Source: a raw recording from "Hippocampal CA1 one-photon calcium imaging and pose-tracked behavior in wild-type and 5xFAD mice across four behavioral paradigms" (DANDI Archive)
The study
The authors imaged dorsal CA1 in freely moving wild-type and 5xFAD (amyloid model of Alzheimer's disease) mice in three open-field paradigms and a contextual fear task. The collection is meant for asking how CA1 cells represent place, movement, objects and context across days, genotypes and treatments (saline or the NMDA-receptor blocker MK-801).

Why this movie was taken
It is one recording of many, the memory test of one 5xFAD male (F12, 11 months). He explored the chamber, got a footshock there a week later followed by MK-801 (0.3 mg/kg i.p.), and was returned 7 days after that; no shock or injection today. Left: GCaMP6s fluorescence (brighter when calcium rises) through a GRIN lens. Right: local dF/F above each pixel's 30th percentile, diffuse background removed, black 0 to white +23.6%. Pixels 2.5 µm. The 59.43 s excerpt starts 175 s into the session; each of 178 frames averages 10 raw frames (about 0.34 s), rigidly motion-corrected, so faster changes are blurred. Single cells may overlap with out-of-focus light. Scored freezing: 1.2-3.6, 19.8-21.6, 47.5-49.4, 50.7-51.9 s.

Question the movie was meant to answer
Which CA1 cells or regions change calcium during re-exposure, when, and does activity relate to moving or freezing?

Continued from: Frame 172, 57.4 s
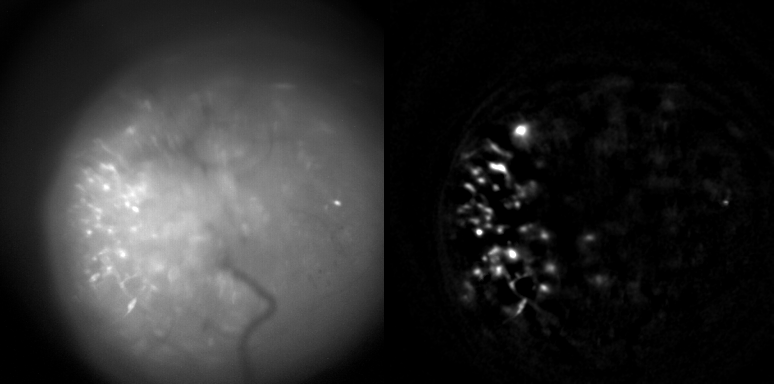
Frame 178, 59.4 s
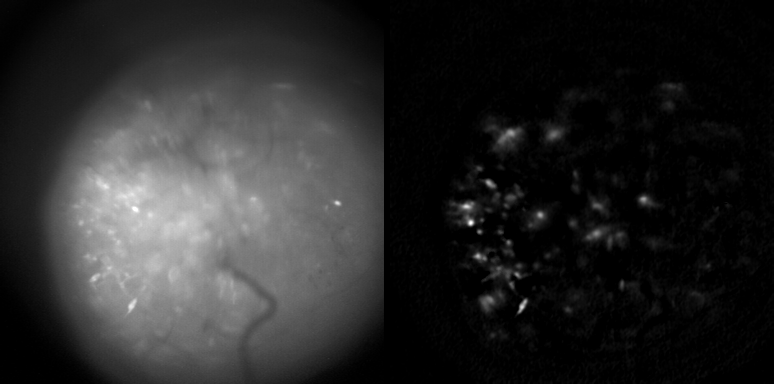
CA1 lets the broad ensemble decay and shifts toward mid-field, still with no freezing scored. The cell above the cluster holds its flare to 57.8 s and fades by 58.4 s as an adjoining source brightens, so activity probably passed to a neighbour. Within the cluster, an upper inner cell and several inner and lower cells peak near 58.1 s, then decline over about a second as bursts end. A soft lower-outer source, probably a deeper cell or neuropil, peaks at 58.4 s. A distant mid-field cell rises from 58.1 s and stays active, and another near the cluster peaks at 58.8-59.1 s. Active sources fall from 17 to 6 between 58.1 and 59.4 s although body motion stays fairly high, so movement alone does not set the count.

The spindle-shaped soma stays elevated while its branches fade again. The far-side cell's weak signal has largely gone by 59.1 s, so its return was not sustained firing and may have been a focus effect.

Across this minute, active cells changed continually, both within and outside freezing. More cells were active when body motion was higher, but no cell was active in all four freezing bouts. One minute without position tracking cannot exclude weaker tuning or an effect of amyloid or MK-801.

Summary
CA1 cells, probably mostly pyramidal, turn input from CA3 and entorhinal cortex into bursts of spikes. Each burst admits calcium, which GCaMP6s reports as a quick rise and a decay over a second or more. Over this minute, small ensembles in the dense cluster kept replacing one another. Cells were recruited one by one at 8.1-9.1 s, then in other orders at 14.1-16.8 s. Compact groups burst at 18.8-19.1, 39.6-40.3, 47.0-47.3 and 52.0-53.1 s, and broader ensembles appeared at 19.8, 24.2, 31.2, 53.4 and 56.4 s. Few cells were active at 28.9-30.2 and 49.0-49.7 s.

Two cells changed more slowly. The isolated far-side cell was active for most of the first 33 s, then nearly silent apart from a weak return at 54.4-58 s. A spindle-shaped cell at the cluster's lower edge rose from 30.5 s to a flat plateau. Place, movement or attention could drive the turnover, but focus shifts probably exaggerated some broad events.

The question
The movie answers this partly. It shows which regions change and when: mostly the dense cluster, then mid-field, plus the far-side cell. Activity relates to movement: the number of active cells per 2 s rose with the body motion index (rank correlation 0.66, above every time-shifted control), and still did without the most vigorous 8 s (0.50) or after allowing for image sharpness (0.52). Raw brightness rose too. A similar link in cell counts appeared in a saline-treated 5xFAD mouse (0.48) and a wild-type mouse (0.61), but not clearly in two other MK-801-treated 5xFAD mice, so it is no signature of amyloid or drug.

Freezing has no distinct signature here. About 8 cells were active during freezing and 9 outside it, a difference within chance, and none was active in all four bouts. Ensembles turned over for 26 s without scored freezing (21.6-47.5 s). The far-side cell nearly lost its signal in the first bout, stayed active in the second and was silent in the third. Recruitment preceded two onsets (19.5 and 47.0 s), and recruitment after freezing was inconsistent (24.2 versus 52.0 s). Four short bouts without position cannot exclude weaker tuning.

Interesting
1. The far-side cell went quiet at 33.2-36.6 s, as fine structure across the field shifted, and returned weakly soon after that shift reversed. Optics probably contributed, but its contrast fell by well over a third while nearby static structure lost about 6%. What looks like the same cell, at the same place beside the vessel in this mouse's open-field recording, was active during running and silent while he was nearly still. It may be place- or speed-tuned. Confidence is low to moderate. Test with position tracking and a calcium-independent label.

2. The spindle-shaped cell's elevation lasted nearly half a minute. It could be a tonically firing interneuron or a cell with poor calcium clearance, but its flat signal, and the way its tail and nearby branches sharpened with it, fit a local focus change at least as well. Amyloid-related hyperactivity is known in CA1 [PMC11237084], yet signals lasting over 15 s also occur in the wild-type and saline recordings. I am confident of the change, not of its cause. Test with cell-type and plaque labelling and a static reference.

3. Neighbouring cells repeatedly formed compact active groups (19.1, 40.3, 47.3, 52.4 s). Activity correlated more than chance between sources within about 75 µm (0.17 at 20-35 µm, 0.04 at 50-75 µm), and far less beyond that. Shared input or local excitability could do this, but so could scattered light, which acts over the same range. Test with two-photon imaging.

